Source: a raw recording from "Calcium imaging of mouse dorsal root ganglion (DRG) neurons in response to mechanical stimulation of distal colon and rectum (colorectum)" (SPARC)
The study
Colorectum, spinal nerves and attached DRGs (T12 to S1) are kept in 32–34°C Krebs solution. The colorectum is distended, sheared by fluid flow, then perfused with chemicals, to characterise the responses of its sensory neurons and map where they lie.

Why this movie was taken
It is one of many recordings in the collection, not chosen for what it shows, and may be uneventful. It films the L6 DRG of a male, 23 weeks, zymosan group; the file name indicates mucosal shear. "Lyr2" may mean a second focal layer (unsure). VGLUT2 neurons express GCaMP6f (brighter when calcium rises); few serve the colon. Top: widefield fluorescence, reduced. Bottom: same field, aligned, each spot's rise over baseline relative to its surroundings (black none, white 4%), lightly smoothed in space and time. It hides field-wide changes; focus shifts, movement or debris can light it up, and rings or crescents during shifts are probably dust. 175 frames, one in 12 kept, about 35 s (timed from this mouse's other recordings), so brief events can be missed. Stimulus onset and scale are not recorded.

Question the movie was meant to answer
Do any neurons in this ganglion change calcium during colorectal mucosal shear, and if so which and when?

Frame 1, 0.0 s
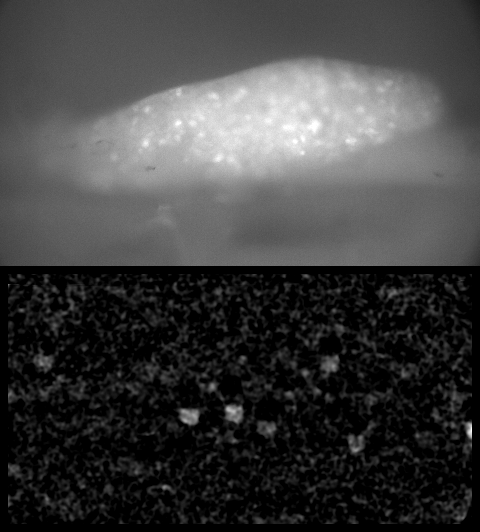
This dorsal root ganglion holds the cell bodies of L6 sensory neurons, whose peripheral axons reach pelvic organs, including the colorectum, and whose central axons enter the spinal cord. Flow across the mucosa should deform afferent endings, open mechanically gated channels and, if threshold is reached, fire action potentials. When spikes invade the soma, voltage-gated channels admit calcium, which GCaMP6f reports; in a similar preparation its signal followed single spikes up to about 4 Hz and merged at 8 Hz (PMC6513768). The test is whether shear recruits any of the few colonic neurons here, in an animal whose zymosan treatment may have sensitised its afferents.

Individual VGLUT2 somata stand out as bright spots against haze from deeper cells. Their unequal brightness may reflect GCaMP level, depth or resting calcium, so a bright soma is not necessarily firing. Most compact patches in the rise map are probably dust, because similar ones lie outside the ganglion and some have a dark counterpart just above, as expected if dust shifted relative to the aligned tissue. One smaller spot deep in the ganglion body has no such partner and may be a soma whose calcium is already raised, but a single noisy frame cannot show that. Whether shear has begun is unknown.

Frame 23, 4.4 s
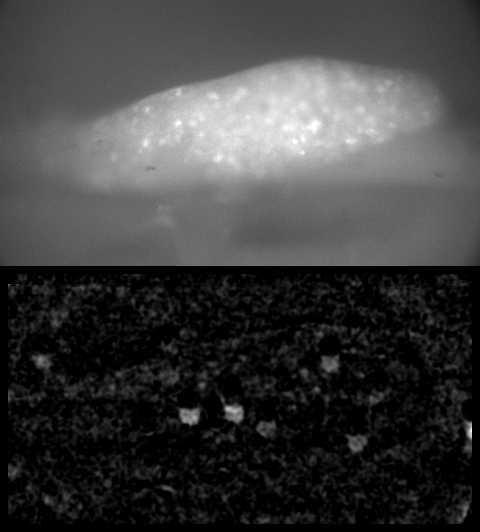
One L6 neuron, deep in the ganglion body, is probably finishing a burst that began before the recording. Its small, compact rise is brightest in the first frame, fades to about a third within half a second, revives slightly at 0.8 to 1.0 s and is gone by 1.4 s. That fits calcium being cleared after firing, with perhaps a few more spikes on the way. The tissue holds still meanwhile, so movement explains it poorly. No other neuron shows a convincing response, and the bright somata keep their relative brightness.

The larger patches stay in place at nearly constant strength. Steady firing could hold a plateau, but that would not explain similar patches outside the ganglion or their dark partners, so the dust explanation is stronger. The faint band along the ganglion's flank is diffuse rather than cell-shaped, so it more likely reflects slight tissue movement or a focus shift than neurons firing together.

Activity at the very start could be spontaneous, or could follow a stimulus given before filming. Zymosan-sensitised afferents might fire without a stimulus, but one fading signal cannot show that. The silence elsewhere may mean that shear has not started, is below threshold, or acts on endings whose somata lie outside this layer.

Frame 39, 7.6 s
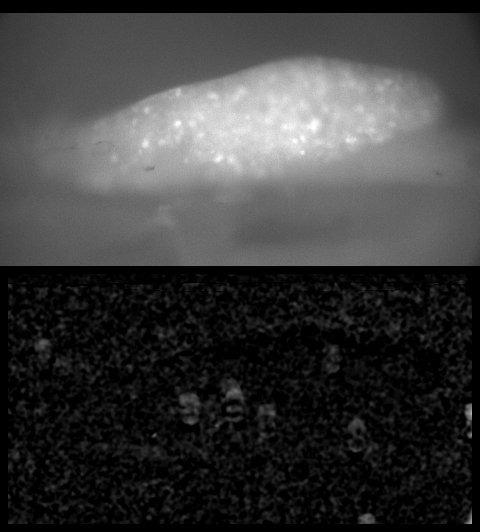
The ganglion moves as a whole between 7.4 and 7.6 s, perhaps because flow through the colorectum has begun to pull on the attached nerve. In this mouse's probable distension recordings the ganglion shifts in steps of about five seconds, matching the 5-s pressure steps used in this kind of preparation (PMC6513768), so displacement here probably follows the colorectal stimulus. That makes this jump a plausible onset of shear, although none was recorded and a bath disturbance remains possible. In the same step the steady patches inside and outside the ganglion weaken and break into stacked crescents. Independent somata clearing calcium would each dim in place, so this strongly supports the dust explanation. The faint flank band fades too, as expected if it came from displacement rather than firing.

Before the jump, a very small spot beside the lower soma cluster begins a slow, weak rise from about 6 s, clearest at 7.2 to 7.4 s, while the tissue is still. Movement cannot easily explain it, so it may be a neuron gradually accumulating calcium, but it is faint and smaller than the deep soma's spot. If it is a neuron, its rise began before any flow signalled by the jump. No other soma shows a response before or with the movement.

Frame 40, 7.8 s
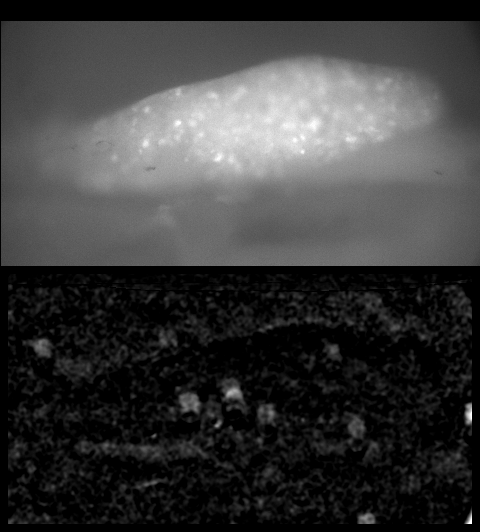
The ganglion is still being displaced, and no L6 soma shows a convincing calcium response. The realignment correction has grown again in about 0.2 s, widening the empty strip. The broken patches have re-formed in their old places, but their dark partners now lie on the opposite side from where they were at the start. A firing soma could not do this; dust could, if the tissue has passed through its baseline position and out the other side.

The flank band has returned, together with a thin rim along the ganglion's capsule edge. Such signals along tissue boundaries suggest slight tilt, deformation or defocus, not shared firing.

One small crescent has brightened beside a bright soma cluster near the lower margin. It does not fill a cell body and appears during the movement, so a shifted soma edge is likelier than calcium entry; a response should fill the soma, then decay. Flow could be pulling on the nerve, but sensory activation remains undemonstrated.

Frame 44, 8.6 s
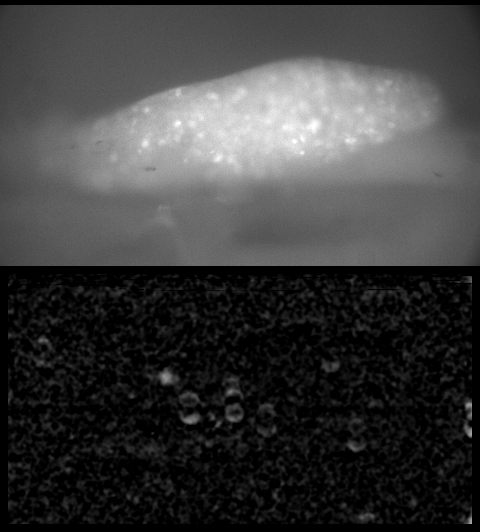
One L6 neuron may now be responding: a compact rise near the ganglion's upper flank is faint at 8.0 s, persists at 8.2 s and is brightest at 8.6 s. It is filled and roughly soma-sized, has no dark partner, and began while the ganglion was held displaced. When the ganglion swings most of the way back between 8.4 and 8.6 s, the dust patches split into rings and crescents and the capsule rim and flank band fade, but this spot stays in place and strengthens. Calcium entry during a spike train would explain that, with GCaMP6f signal accumulating over several hundred milliseconds. Its soma does not stand out in the raw view, so it probably had low resting fluorescence.

The crescent by the lower soma cluster fades with the return, supporting its reading as a shifted edge. Temporal smoothing blurs onset, and focus change remains possible; a decay in place would strengthen the case. Whether shear, nerve traction or spontaneous firing drove this neuron is unknown.

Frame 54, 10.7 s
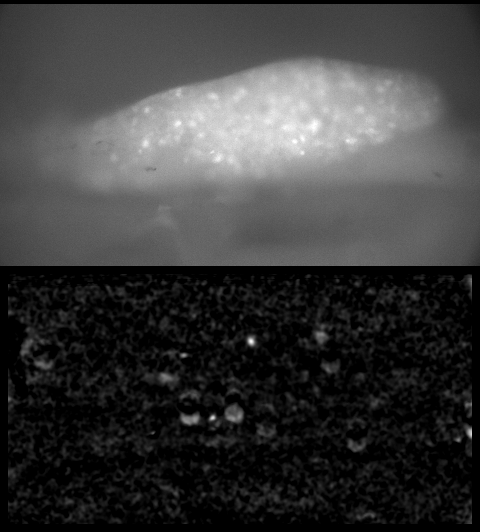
A second L6 neuron, just beneath the capsule on the ganglion's upper edge, probably begins firing at about 9.3 s, some 1.7 s after the first jump. Its compact, filled rise peaks around 10.1 to 10.3 s and dips slightly by 10.7 s. It has no dark partner and holds its place while the ganglion swings back and forth every few hundred milliseconds, making this the strongest case so far for calcium entry during a spike train. In one of this mouse's probable distension recordings a soma at the same place brightens only while the ganglion is held displaced, with several rises starting about a second or less after a step begins. This cell may therefore be an afferent that the colorectal stimulus can drive.

The upper-flank spot brightens until about 9.5 s and has only begun to fade by 10.7 s. It is wider and softer-edged than the capsule neuron and has been present mainly while the ganglion swings, so a deeper, blurred neuron and a focus change both remain possible.

The very small spot beside the lower soma cluster climbs steadily across the same swings, continuing the rise that began before the jump. The earlier crescent, which lies just beside it, followed the movement instead. Another rise toward the ganglion's far end is clear only around 10.7 s.

Staggered onsets suggest individually recruited afferents rather than one field-wide artefact. Shear is a plausible driver of the capsule neuron, with nerve traction and spontaneous firing still possible.

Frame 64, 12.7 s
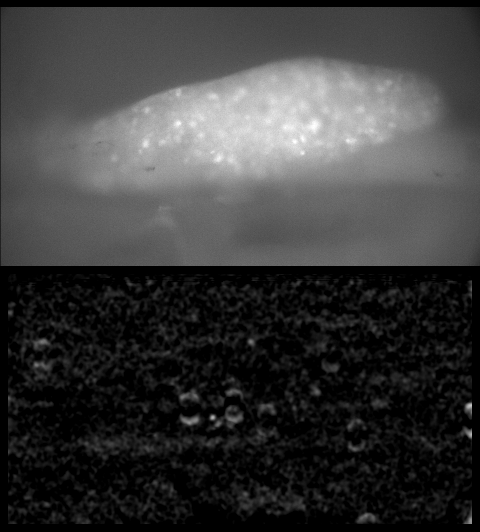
The L6 neuron beneath the capsule appears to sustain a spike train and then stop. Its rise strengthens again by 11.1 s and stays high until about 12.1 s, so the easing at 10.7 s was a dip, not the start of recovery. It then weakens at 12.3 s and has fallen to about a third by 12.7 s. A single brief burst would have faded sooner; this plateau of nearly three seconds suggests continued firing, probably too fast for single spikes to separate, and the fall suggests that spikes stopped or slowed sharply while calcium was cleared. The ganglion swings repeatedly through both the plateau and the fall without the signal following each swing, which favours calcium over movement.

The upper-flank rise is weak from about 11.5 s, as is the one toward the tapered end, and both remain uncertain. The very small spot by the lower soma cluster stays high throughout without a clear decay. Since its rise began before the ganglion moved, slow calcium accumulation or steady firing now fits better than an offset soma edge. The returning flank band is probably movement. A response that starts soon after the ganglion is displaced and ends while it is still displaced would fit an afferent adapting to shear, but the stimulus timing is only inferred.

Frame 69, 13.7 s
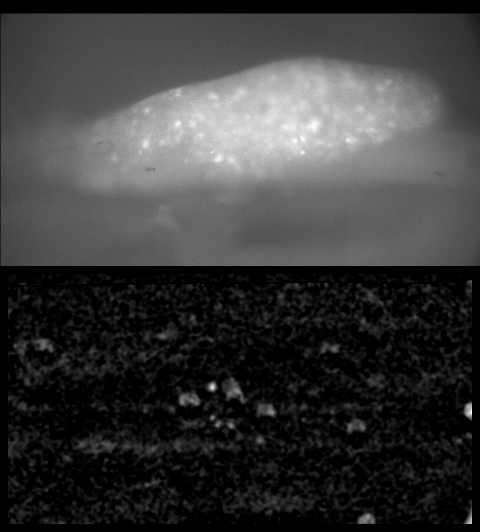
The L6 neuron deep in the ganglion body, which was dimming when the recording opened, probably starts a new spike burst: its soma is indistinguishable from background at 13.3 s, clear at 13.5 s and brightest in this interval at 13.7 s. This rise over 0.2 to 0.4 s fits calcium entry through voltage-gated channels. The ganglion's swings end by about 13 s and it then holds nearly still in its displaced position while the neighbouring dust patches change little, so movement explains this compact, filled, isolated rise poorly. It is the cleanest onset so far, though its decay is not yet seen.

The capsule neuron loses its remaining signal by about 13.5 s, supporting cessation of firing and calcium clearance. The upper-flank spot has gone by about 13 s, as the swings end, which makes a focus effect more likely for it. Around the lower soma cluster, two small spots step up with the shift and are probably displaced soma edges, while the very small slow spot beside them dims by nearly half without disappearing.

The capsule and deep neurons respond one after another, perhaps reflecting different thresholds or receptive fields. But the deep neuron's activity at the start, while the ganglion was still undisplaced, suggests that it does not need this stimulus to fire.

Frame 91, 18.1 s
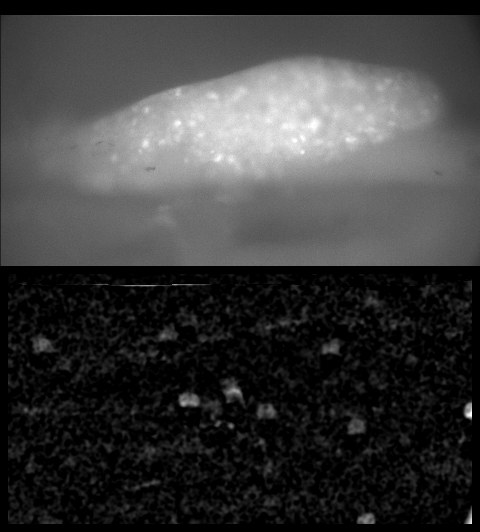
The deep L6 neuron completes its calcium response. Its soma signal climbs quickly to a plateau at about 13.9 to 14.7 s, is still strong at 15.1 s, only a trace at 15.9 s and gone by 16.7 s, with a slight shoulder near 16.2 s that may be a few late spikes. The neighbouring dust patches hold their places meanwhile, so movement cannot easily explain this rise and decay in place, now the most convincing response in the recording. The time course fits a spike train of roughly a second, followed by calcium extrusion and uptake into stores, probably by plasma-membrane and ER pumps.

Just below it, the very small slow spot by the lower soma cluster brightens again to a peak at about 15.3 s and then fades to a trace by 18.1 s, while its two neighbours persist. Displaced edges should change together, so this spot is more likely a weak, slow response in its own right, with one long rise from about 6 s and a second peak here. Its small size leaves doubt about whether a whole soma is in focus.

No new neuron is recruited by 18.1 s, although the ganglion stays displaced. The deep neuron's silence could reflect adaptation or a spontaneous burst ending; shear remains unproven as its driver.

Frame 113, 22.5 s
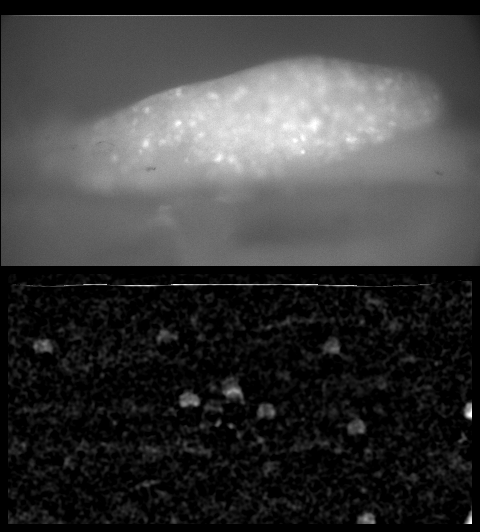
The deep L6 neuron probably fires a brief burst just before the end of this interval. Its compact, filled signal is absent at 20.9 s, faint at 21.3 s, brightest at 21.9 s and weak at 22.5 s, while the dust patches on either side hold their shape and strength, so tissue movement explains it poorly. It sits exactly where the burst that plateaued near 14 s was seen, so it is the same cell firing again. The rise is only a little over half as large and much shorter, which suggests fewer spikes and less calcium for the soma to clear.

Otherwise the ganglion is quiet: the capsule neuron does not recover, the upper-flank spot stays absent, and the slow spot by the lower soma cluster is gone from about 19 s. Its two small neighbours persist almost unchanged, which fits displaced soma edges better than firing. The ganglion remains displaced and drifts only slowly, with no abrupt jump before the burst, so sudden nerve traction is a less likely trigger. This cell was also active at the start, before the ganglion moved, so repeated spontaneous bursts fit at least as well as shear.

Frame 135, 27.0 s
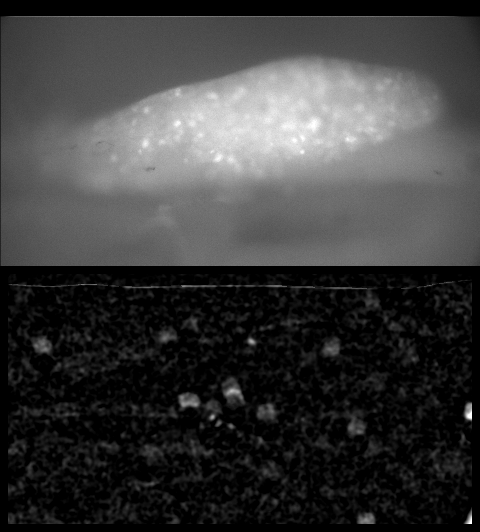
The L6 neuron beneath the capsule, active earlier from 9.3 to 12.7 s, starts firing again. A small rise at its exact position appears briefly at 22.7 to 23.1 s. From 24.9 s it brightens repeatedly, peaking near 25.1, 25.8 and 26.8 s with partial fading between. Peaks about a second apart could be single spikes or small groups of spikes, since GCaMP6f can follow individual spikes at that rate (PMC6513768). Each peak is little more than half as strong as the earlier plateau, so firing is probably sparser. The tissue drifts only slightly meanwhile, which explains this on-off pattern poorly.

The deep neuron's last trace is gone by 22.9 s, and it then gives one small, brief rise at 26.4 to 26.8 s, about a quarter as large as its strongest. Around the lower soma cluster, the very small slow spot climbs again from about 25 s to a new high by 27.0 s, while its two neighbours stay level, so a second slow calcium rise fits it better than a drifting soma edge.

Three sites are thus active together late in the displaced period, each with its own timing, which argues against a shared artefact. If the displacement marks flow, the capsule neuron was silent for most of its middle and then resumed, so it is not simply adapting. Shear remains an unproven driver.

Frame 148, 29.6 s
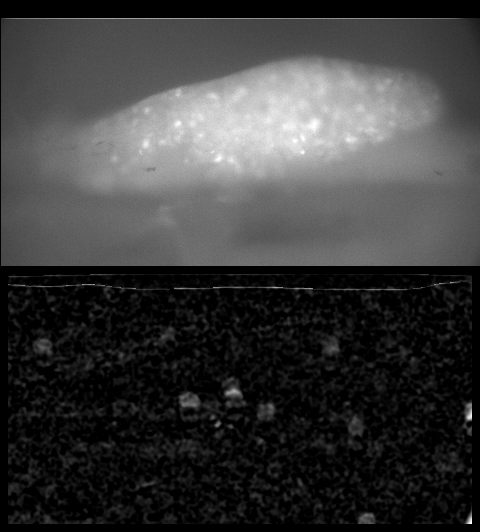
The L6 neuron beneath the capsule appears to fire in separate bursts and then fall silent. Its compact soma signal, strong at 27.0 s, drops by about half at 27.4 s, peaks again at 27.8 to 28.0 s, weakens from 28.2 s and is almost gone by 29.0 s. The dust patches barely change over this time, and the faint capsule rim remains while the soma dims, so drift explains this on-off pattern poorly. Calcium probably enters with each spike or short burst and is partly cleared before the next, so the fading after 28 s suggests that firing stopped.

The very small slow spot by the lower soma cluster peaks at about 27 to 27.5 s and then declines steadily to about a third by 29.4 s. The ganglion barely moves over those two seconds and the neighbouring spots decline less, so slow calcium clearance explains it better than movement. A weak patch near the lower margin has brightened and dimmed only with displacement throughout, so it does not count as a response. The deep neuron is silent, and no other neuron is clearly recruited. The bursting ends before the ganglion shows any abrupt movement, and bursting alone cannot separate shear-evoked from spontaneous firing.

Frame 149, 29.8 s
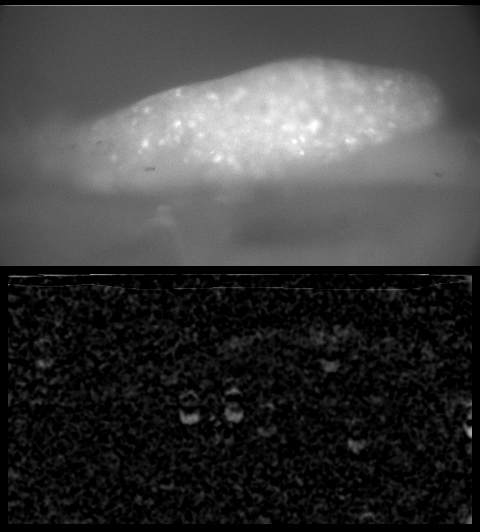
The ganglion swings abruptly most of the way back toward its starting position within about 0.2 s, and no L6 neuron shows a convincing calcium response with it. The realignment correction shrinks from its displaced level to about a quarter of it, while the dust patches inside and outside the ganglion split and shift together relative to the aligned tissue. Independent neurons could not do that.

The displacement has lasted about 22 s. In this mouse's other mucosal-shear recording, from a different focal layer, the ganglion is also displaced for about 22 s, swings at first and then returns abruptly. The shared duration points to a timed stimulus, so this return probably marks flow being switched off and releasing the nerve. That is an inference; no stimulus signal was recorded.

A diffuse band also returns beneath the ganglion's crest. It has no cell-shaped outline, so slight tilt or defocus of the tissue explains it better than neurons firing together. Two small spots by the lower soma cluster dim in the same step, as displaced soma edges should, while the slow spot beside them does not. The neuron beneath the capsule shows no return of its bursts, so any new firing from here would be activity after the probable end of flow.

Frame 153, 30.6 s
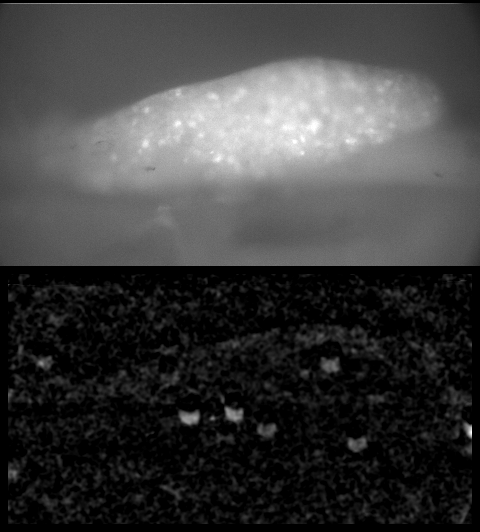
The ganglion settles back towards the position it held at the start of the recording, as expected if flow has stopped and released its pull on the nerve, and no L6 neuron shows a convincing calcium response as it does so. The empty strip left by realignment has almost gone by 30.2 s. The split dust patches merge again, with their dark partners above them as in the first seconds, then hold nearly constant to 30.6 s.

The diffuse band beneath the crest strengthens and spreads toward the tapered end, then stays. It follows the tissue boundary rather than filling somata, so altered tilt or focus explains it better than shared firing. A faint spot under the crest at 30.4 to 30.6 s was also there before the ganglion moved, so it probably belongs to this tissue position rather than to new activity. The very small slow spot by the lower soma cluster, which had been fading, strengthens slightly by 30.6 s, too weakly to interpret.

The capsule neuron's responses so far all fell within the displaced period, as expected for an afferent driven by flow. The deep neuron was also active in the first second, so its firing is not confined to that period. The lack of an immediate response suggests that this sudden movement alone does not readily excite these somata.

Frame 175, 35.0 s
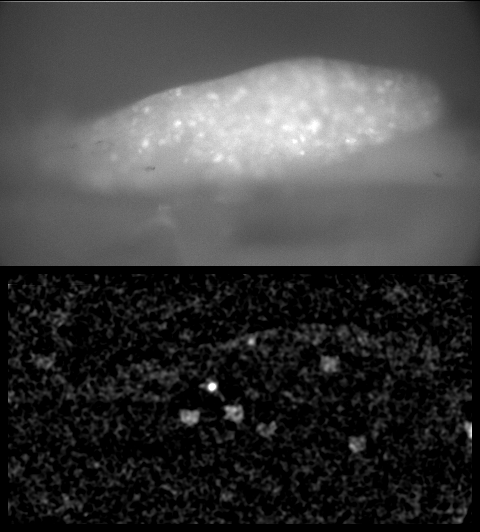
The deep L6 neuron fires strongly again after the ganglion has settled, with a second burst still under way when the recording ends. Its soma shows almost no rise at 31.4 s, a clear one at 32.0 s and a plateau from 32.4 to 33.6 s. The signal dims to about half by 34.2 s, then climbs to its strongest in this interval at 35.0 s. Nearby dust patches hold steady, so calcium entry with spikes, partial clearance and renewed entry explain it better than movement. The final rise is less secure in size, because the last frame seems less smoothed.

The neuron beneath the capsule also fires again: a small rise at its exact position peaks at 32.2 to 32.4 s, fades by about 33 s, and another is growing at 34.8 to 35.0 s. The very small slow spot by the lower soma cluster peaks weakly near 31.4 s and fades.

If the ganglion's return marks the end of flow, both neurons fire without it. For the deep neuron, active before, during and after the displacement, ongoing bursting is the simplest explanation. The capsule neuron's largest response came soon after the displacement began, but these late, smaller events show that it too can fire afterwards, through spontaneous spikes, an after-effect of flow, or contraction of the gut wall. At least two neurons in this ganglion therefore very probably change calcium, at their own times.

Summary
L6 DRG neurons carry signals from pelvic organs, including the colorectum. When spikes reach a soma, calcium enters and GCaMP6f brightens, then dims as pumps clear it. Most somata showed no detectable change, but two neurons fired repeatedly. A deep neuron was fading at 0 to 1.2 s, burst at 13.5–16.5 s (plateau 13.9–14.7 s), again at 21.3–22.5 s, weakly near 26.6 s, and strongly from about 32 s to the end. A neuron beneath the capsule began at 9.3 s, stayed high until about 12.1 s and faded by 13.5 s, then gave smaller events at 22.9 s, 24.9–28.8 s, 32.3 s and 35.0 s. A very small spot by the lower soma cluster rose slowly from about 6 s, peaked near 10.7 and 15.3 s, faded by 19 s and rose again near 27 s; it may be a third. A broad rise on the upper flank (8.0–12.5 s) came and went with the ganglion's swings and may be a focus effect. The whole ganglion was displaced from 7.6 to 29.8 s; dust patches and boundary bands tracked that movement.

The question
Partly answered. At least two neurons very probably change calcium: the deep neuron and the capsule neuron, each returning to exactly the same place while the dust patches beside them behaved differently. Stimulus timing was not recorded, but the 22 s displacement probably marks the flow: this mouse's other shear recording shows one of the same length, and its distension recordings show steps of about 5 s, matching the protocol of this kind of preparation (PMC6513768). On that timing, the capsule neuron is the best candidate for a shear response: silent before, it fired its largest burst 1.7 s after the displacement began. It also fired after the return, so this is not proof. The deep neuron fired before, during and after, so shear is not needed to explain it. Brief events may be missed between the kept frames.

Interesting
1. The capsule neuron may serve the colorectum. In this mouse's probable distension recording of the same layer, a soma at its position brightens in all four displaced periods and stays quiet between them. Responding to both stimuli would make it a muscular-mucosal afferent, a class that made up about 18% of colorectal afferents in L6 (PMC6513768). Confidence is moderate, because it fails to follow either stimulus throughout. Repeated trials with recorded stimulus times, or retrograde tracing from the colon, would test it.

2. The deep neuron seems to burst on its own. It also fires in the distension recording, with its largest burst straddling the end of a step. I am confident of the recurrence, less so that it is spontaneous; it could serve another pelvic organ. Recording without stimulation, then with the peripheral nerve blocked, and comparing zymosan with saline animals would test whether inflammation promotes it.

3. The capsule neuron switches from a plateau of nearly three seconds to peaks about a second apart. This might reflect a strong first response to flow followed by sparse spikes, or contractions of the gut wall. Confidence is low. Full-rate traces with gut pressure recorded would separate these.

